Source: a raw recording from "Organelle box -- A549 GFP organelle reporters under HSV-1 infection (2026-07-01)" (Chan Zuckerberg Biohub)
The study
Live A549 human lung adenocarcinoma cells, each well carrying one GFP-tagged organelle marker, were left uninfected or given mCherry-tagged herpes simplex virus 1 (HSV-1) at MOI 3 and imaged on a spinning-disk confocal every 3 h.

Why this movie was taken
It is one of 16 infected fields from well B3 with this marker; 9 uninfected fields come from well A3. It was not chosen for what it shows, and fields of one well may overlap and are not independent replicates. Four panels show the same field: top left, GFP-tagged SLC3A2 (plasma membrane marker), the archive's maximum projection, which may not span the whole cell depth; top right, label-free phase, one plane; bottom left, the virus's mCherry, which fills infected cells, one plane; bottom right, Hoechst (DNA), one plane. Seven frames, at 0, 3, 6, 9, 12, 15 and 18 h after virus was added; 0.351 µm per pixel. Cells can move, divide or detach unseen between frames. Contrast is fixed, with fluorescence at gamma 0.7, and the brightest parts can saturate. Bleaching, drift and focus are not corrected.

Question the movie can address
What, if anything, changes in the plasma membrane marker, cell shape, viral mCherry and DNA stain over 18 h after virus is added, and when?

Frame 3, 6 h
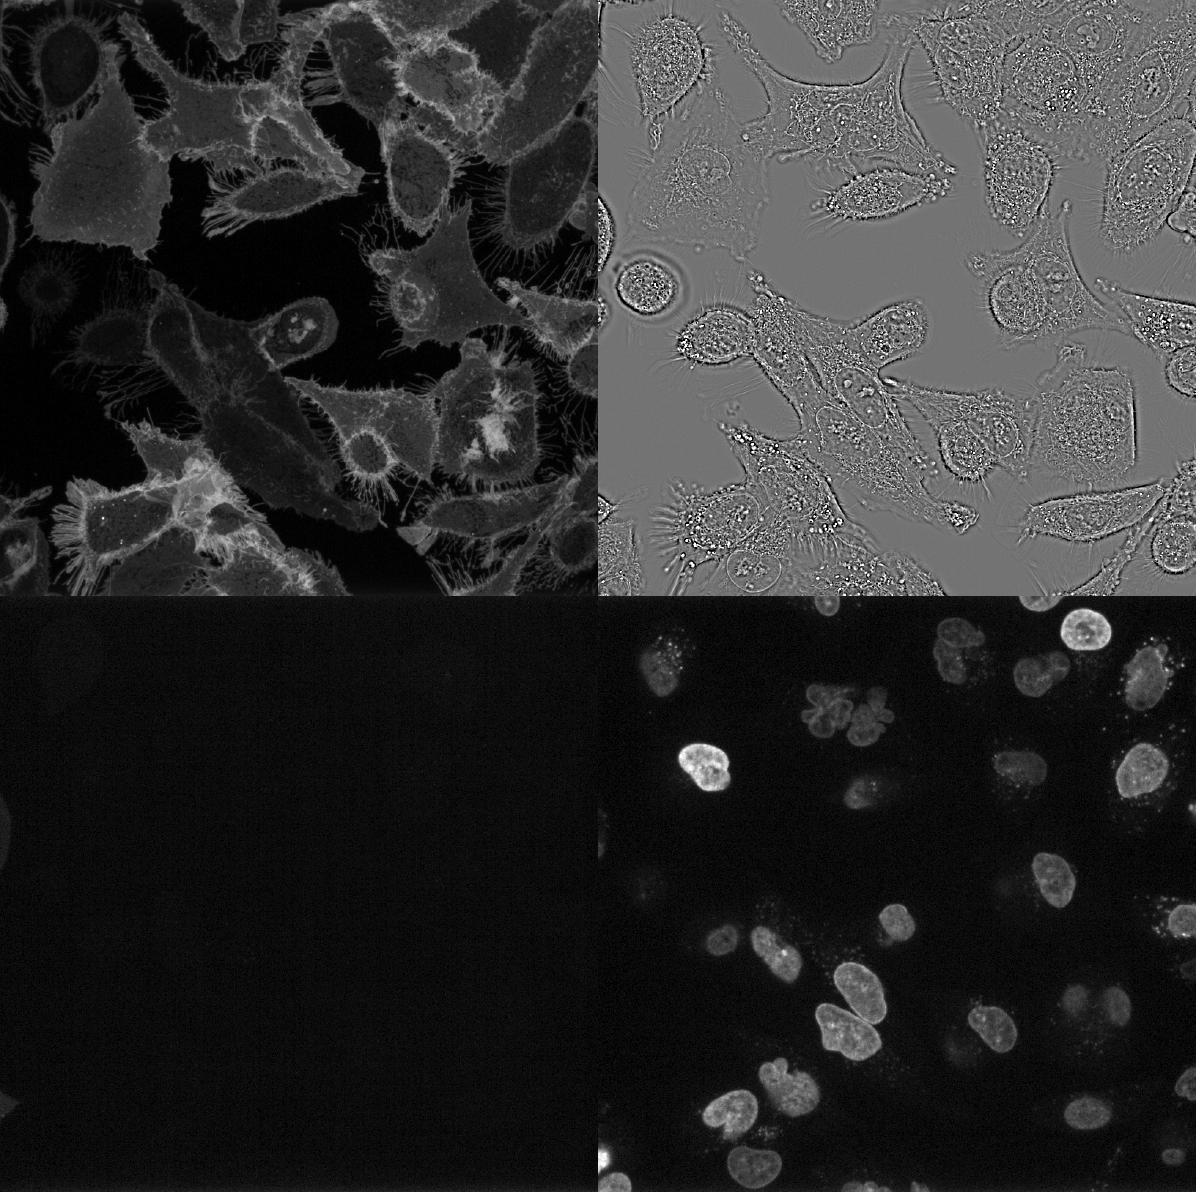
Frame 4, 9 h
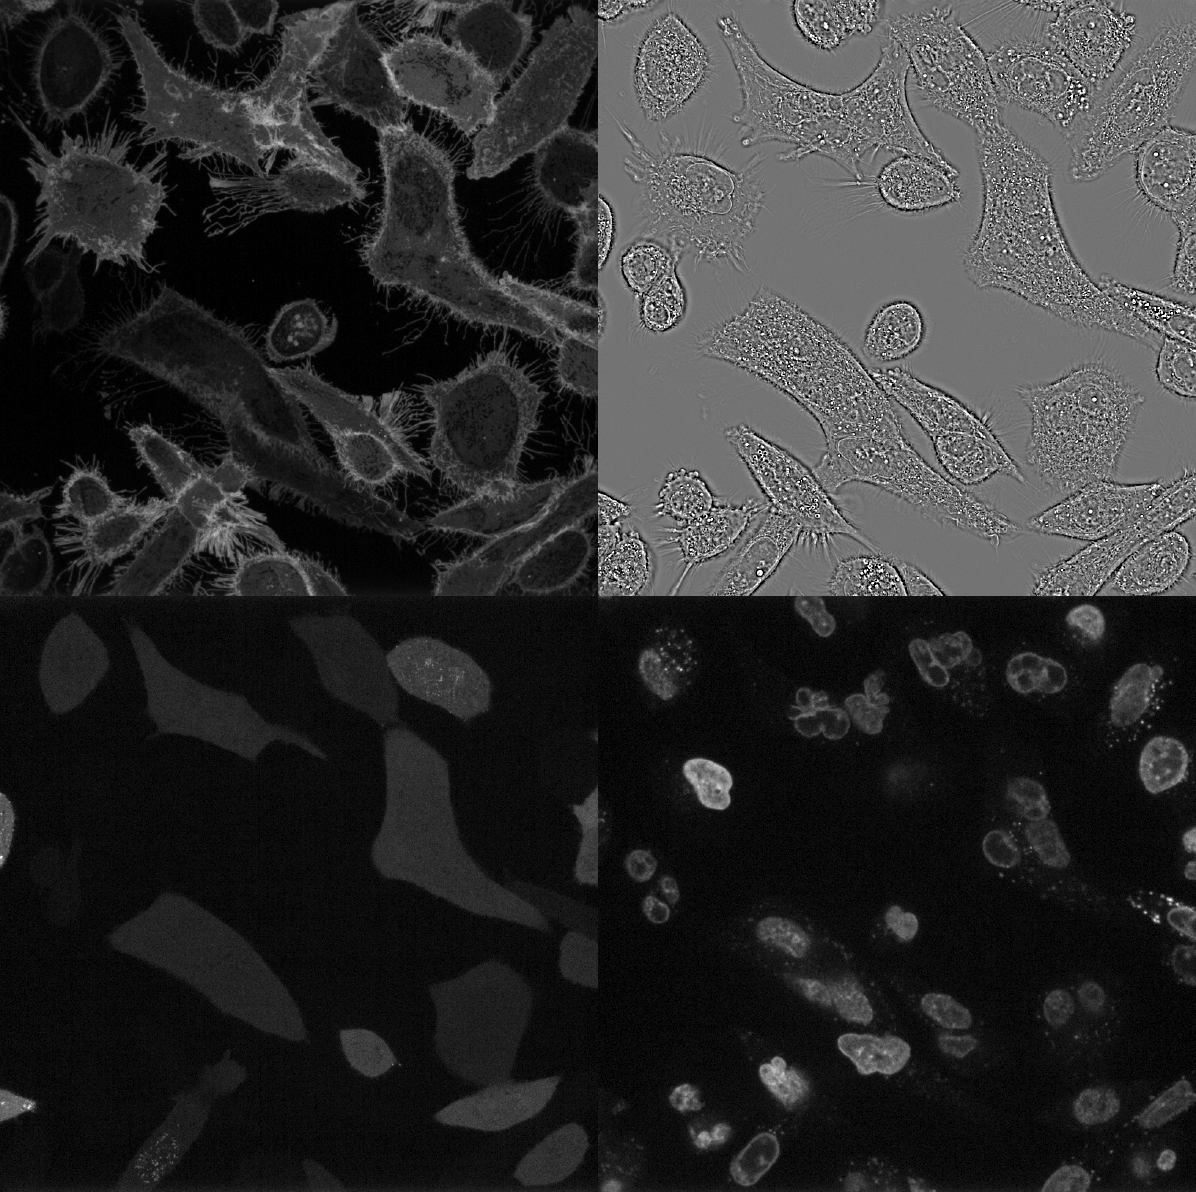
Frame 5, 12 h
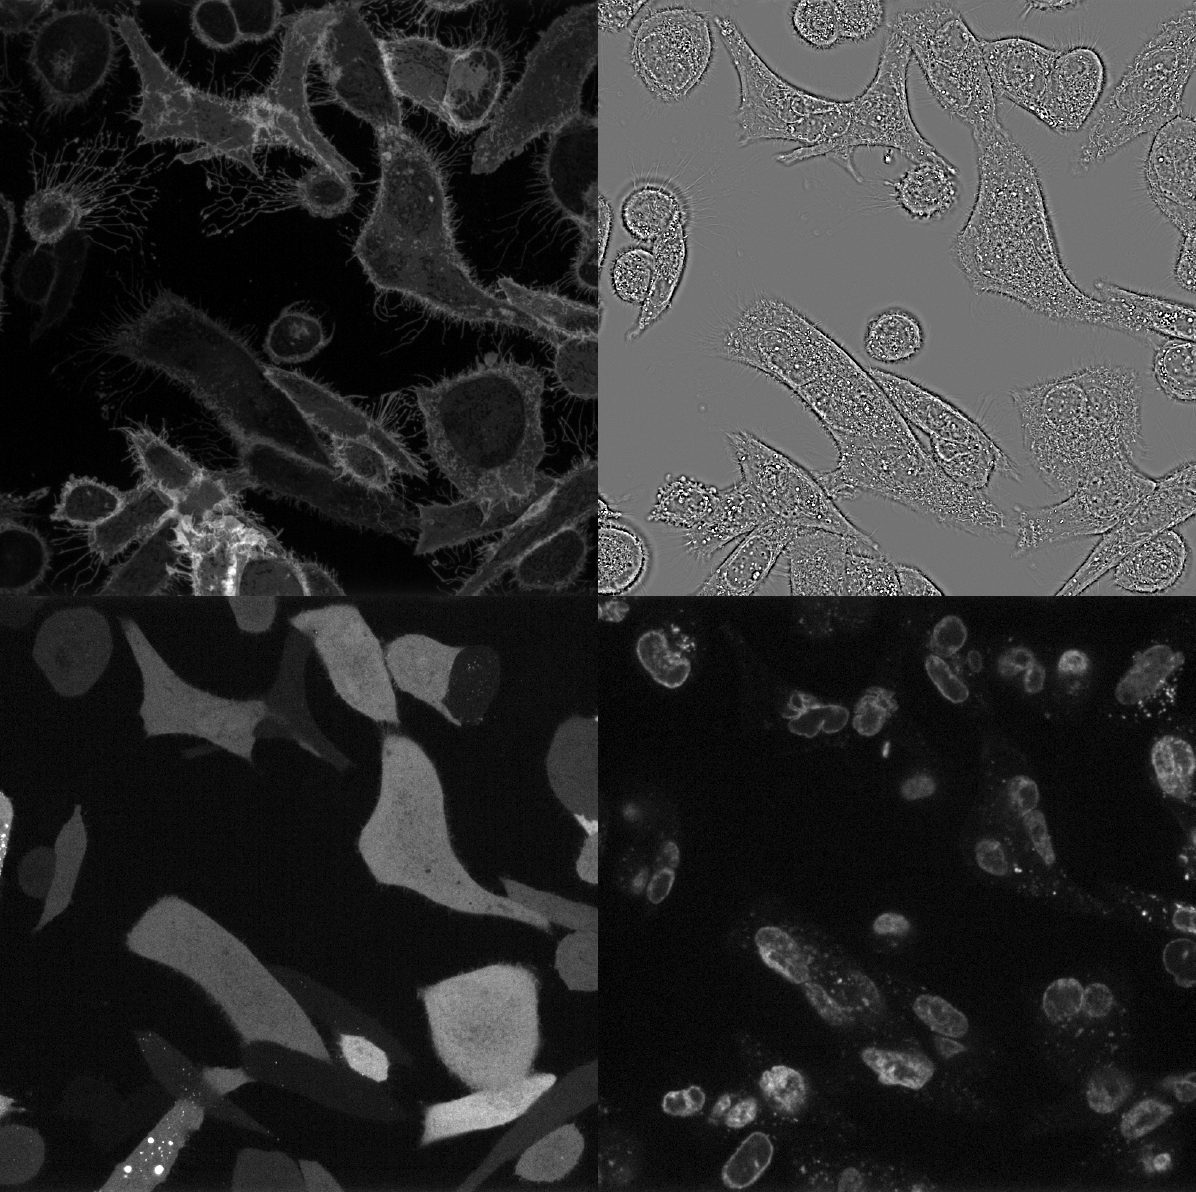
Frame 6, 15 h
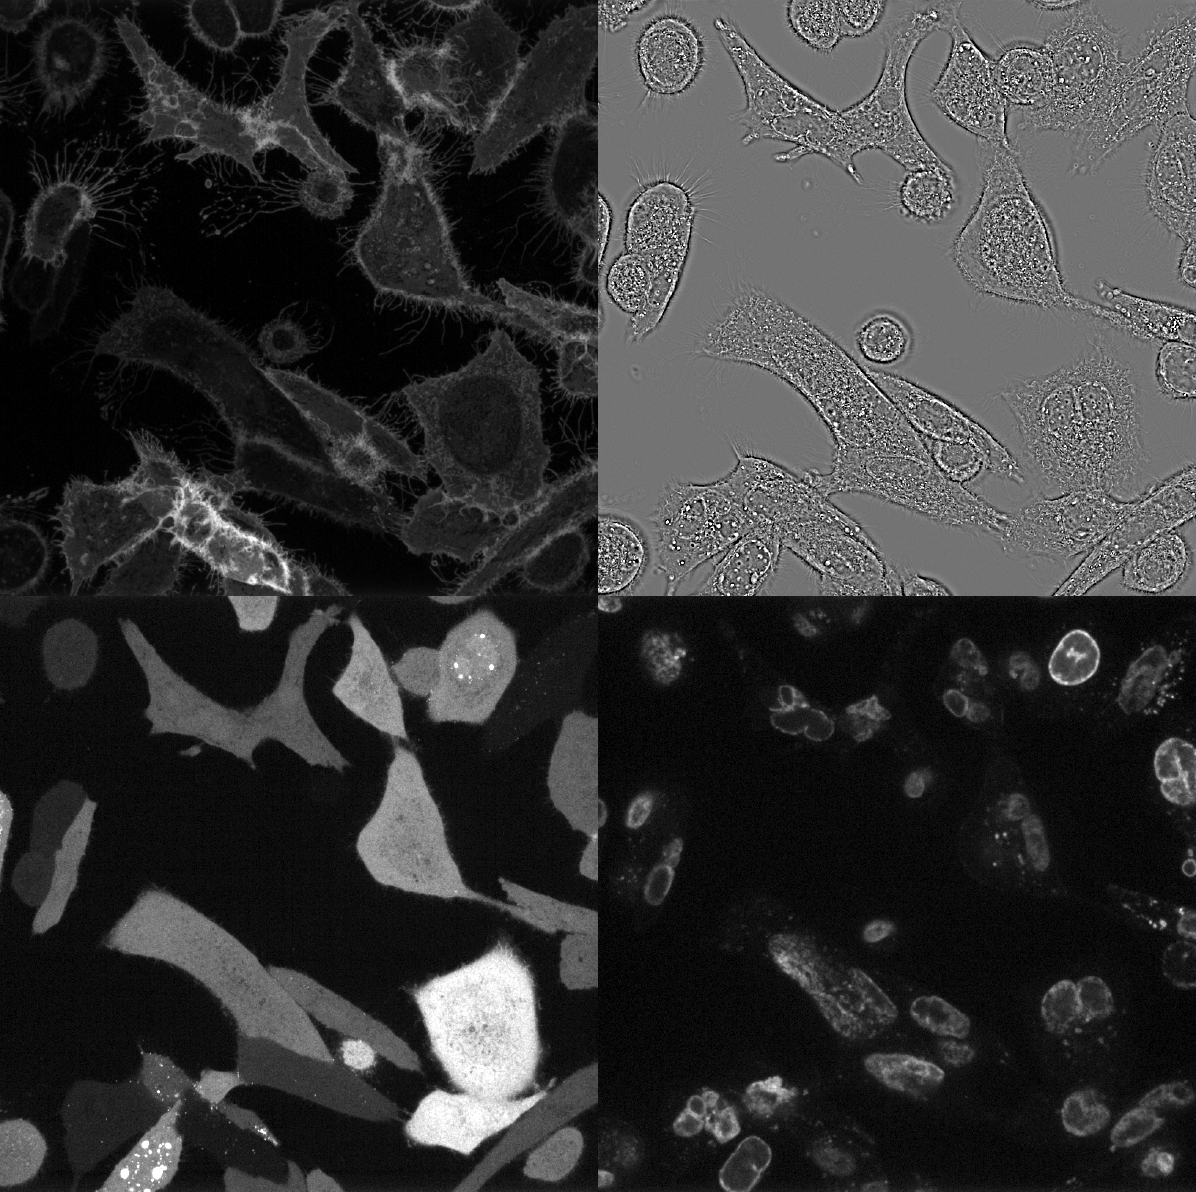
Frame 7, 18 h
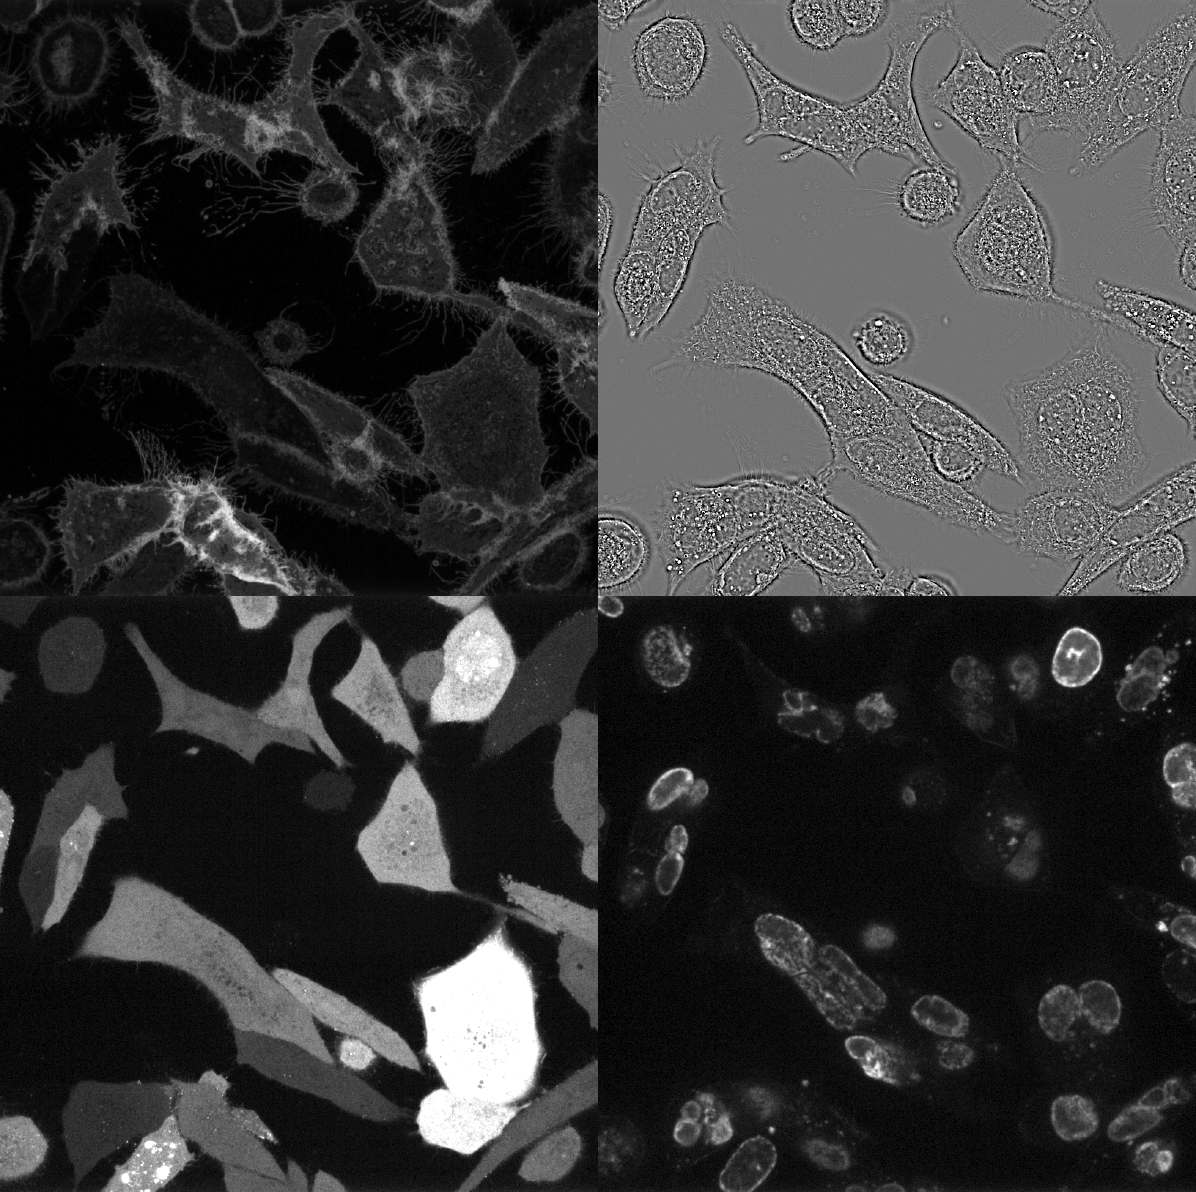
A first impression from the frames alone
Candidate syncytium: three outlined cells become one body with even mCherry. Seen: three separately outlined cells at 6 h are replaced at 9 h by one SLC3A2 outline holding three nuclei and nearly equal mCherry, which stays even as it rises to 18 h. Established: HSV-1 glycoproteins can fuse cells, though many strains fuse little in culture. SLC3A2 (CD98hc) was also described as a fusion-regulatory protein in other virus systems. Inference: early fusion, possibly helped by overexpressed tagged SLC3A2. The 3 h gap hides the merging.

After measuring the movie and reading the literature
Some herpes-infected lung cells appear to merge
Between 6 and 9 hours after herpes virus was added, three neighbouring lung cells became what looks like one cell with three nuclei and an even pool of viral red protein, one of three such apparent mergers identified by eye in the four infected movies examined.

What is missing comes first. Fusion needs a test of cytoplasmic continuity, and viral cause needs a fusion block or independent wells; neither can be run here. An automated count of nucleus pairs without a GFP border gives no infected excess at 6 or 9 h (23/198 infected, 4/34 uninfected at 9 h). It is higher in infected fields at 12 and 18 h, but these fields overlap and come from one well. The claim therefore rests on three events picked by eye in four infected movies.

Herpes simplex virus displays fusion glycoproteins on infected cells, but fusion in culture is described as rare for ordinary strains. In the body named by the first reader, an upper and a lower cell are separated by a dark gap at 6 h, with GFP falling to 10 grey levels. A third, rounded cell lies against the lower one. Its border there is already weak, so these two may have been joined or overlapping by 6 h. At 9 h three nuclei lie in one outline with no sharp border between them, and by eye no neighbour is missing.

The viral mCherry fits one compartment. Four parts differ by at most 14% at 9 h. Among 12 other bodies, 1 of 220 trios agrees so closely, although 9% of pairs do. Evenness persists to 18 h within 22%, without saturation. The 6 h signal is too faint to show that the cells differed before.

A second body in the field offers better evidence of mixing: two of its three cells had faint mCherry at 6 h and the third none, about 3 null SD apart, yet it is even to 12% at 9 h. Against it, its nucleus pair fails the seam cut-off at 9 h. In B3_1, mCherry-dark cells beside a dim one at 9 h are replaced by one multinucleate body at 12 h. B3_14 shows no evident case; two uninfected movies show none by eye.

Fusion remains the best reading of the main body, about 85%. Overlap of unfused cells is the main rival: the projection can stack cells, and mCherry and DNA are single planes. Viral glycoproteins as the cause are inferred; help from tagged SLC3A2 is untested.

The record does not mention fusion or name the strain. The nearest paper opened shows limited membrane fusion by isolate HN19. What is left is a live example of a known effect. Counting multinucleate bodies in the archive's other marker lines would test the SLC3A2 idea.

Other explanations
1. Overlapping or tightly apposed unfused cells, about 11%. For: third cell rounded against the second at 6 h; 3 h gaps; seam-free pairs also occur in uninfected fields (4/34 at 9 h). Against: no mCherry step, no sharp GFP border, one phase outline at 9 and 12 h.
2. Already multinucleate cell moved in, or failed division, about 4%. Against: three nuclei trace from 3 h and none is left over by eye. The second and third cells could have been joined by 6 h.
3. Mechanism, fusion from without by input virus, about 5%: outlines of upper and lower cells are separate at 6 h; described for strains such as ANG.
4. Syncytial variant versus low-level ordinary fusion: undecided; strain not named. Most cells stay separate.
5. SLC3A2-GFP promotes fusion: untested, about 5%.

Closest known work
Nearest: PMC10675736 (opened at passages). HSV-1 isolate HB94 makes clear syncytia, HN19 only a small portion of membrane fusion. Same: limited fusion by some HSV-1 isolates. Differs: MOI 0.01, fixed at 24 h, ZO-1 stain, no tracking. Left as new: only a live view of three candidate events in A549 with a membrane marker, one dated to 6-9 h.
PMC5962101 (opened at passages): fusion rarely occurs in HSV-1 infection; KOS and 17 fuse Vero cells with salubrinal.
PMC13556964 (review, opened at passages): clinical isolates rarely syncytial; mutants in gB, gD, gK, UL20, UL24 are.
PMC10892784 (opened at passages): ANG forms syncytia and fuses from without.
PMC5676043 (opened at passages): time-lapse of reporter HSV-1 in H1299; the passages returned did not concern fusion.
SLC3A2/CD98 with HSV fusion: three searches found nothing direct; its role with other viruses is a lead from memory.

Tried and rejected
Automated seam-free pair count as proof of excess fusion: rejected, infected equals uninfected at 6 and 9 h. Adding the mCherry criterion gives 13, 22 and 13 infected pairs at 9, 12, 18 h, but it cannot be met in uninfected wells, so it is no control. First mCherry null (0.3%) included the candidate bodies; replaced by 1 of 220 trios without them. Content mixing in the main body: not significant. GFP thresholding for cell area at 6 h merged all cells. Fixed-threshold mCherry masks at 12-18 h merged neighbours. Hoechst drop in the lower nucleus (57.7 to 36) not used: one plane, bleaching. The right seam in B3_1 and the bright strip there not counted: a GFP seam or mCherry border persists. Projection: the GFP maximum projection should not erase a lateral border within its depth, but can superimpose stacked cells and may miss depth; mCherry and DNA are single planes and could miss a cell above or below. Gamma was undone for the mCherry ratios; no saturation in the main-body disks at 12-18 h.

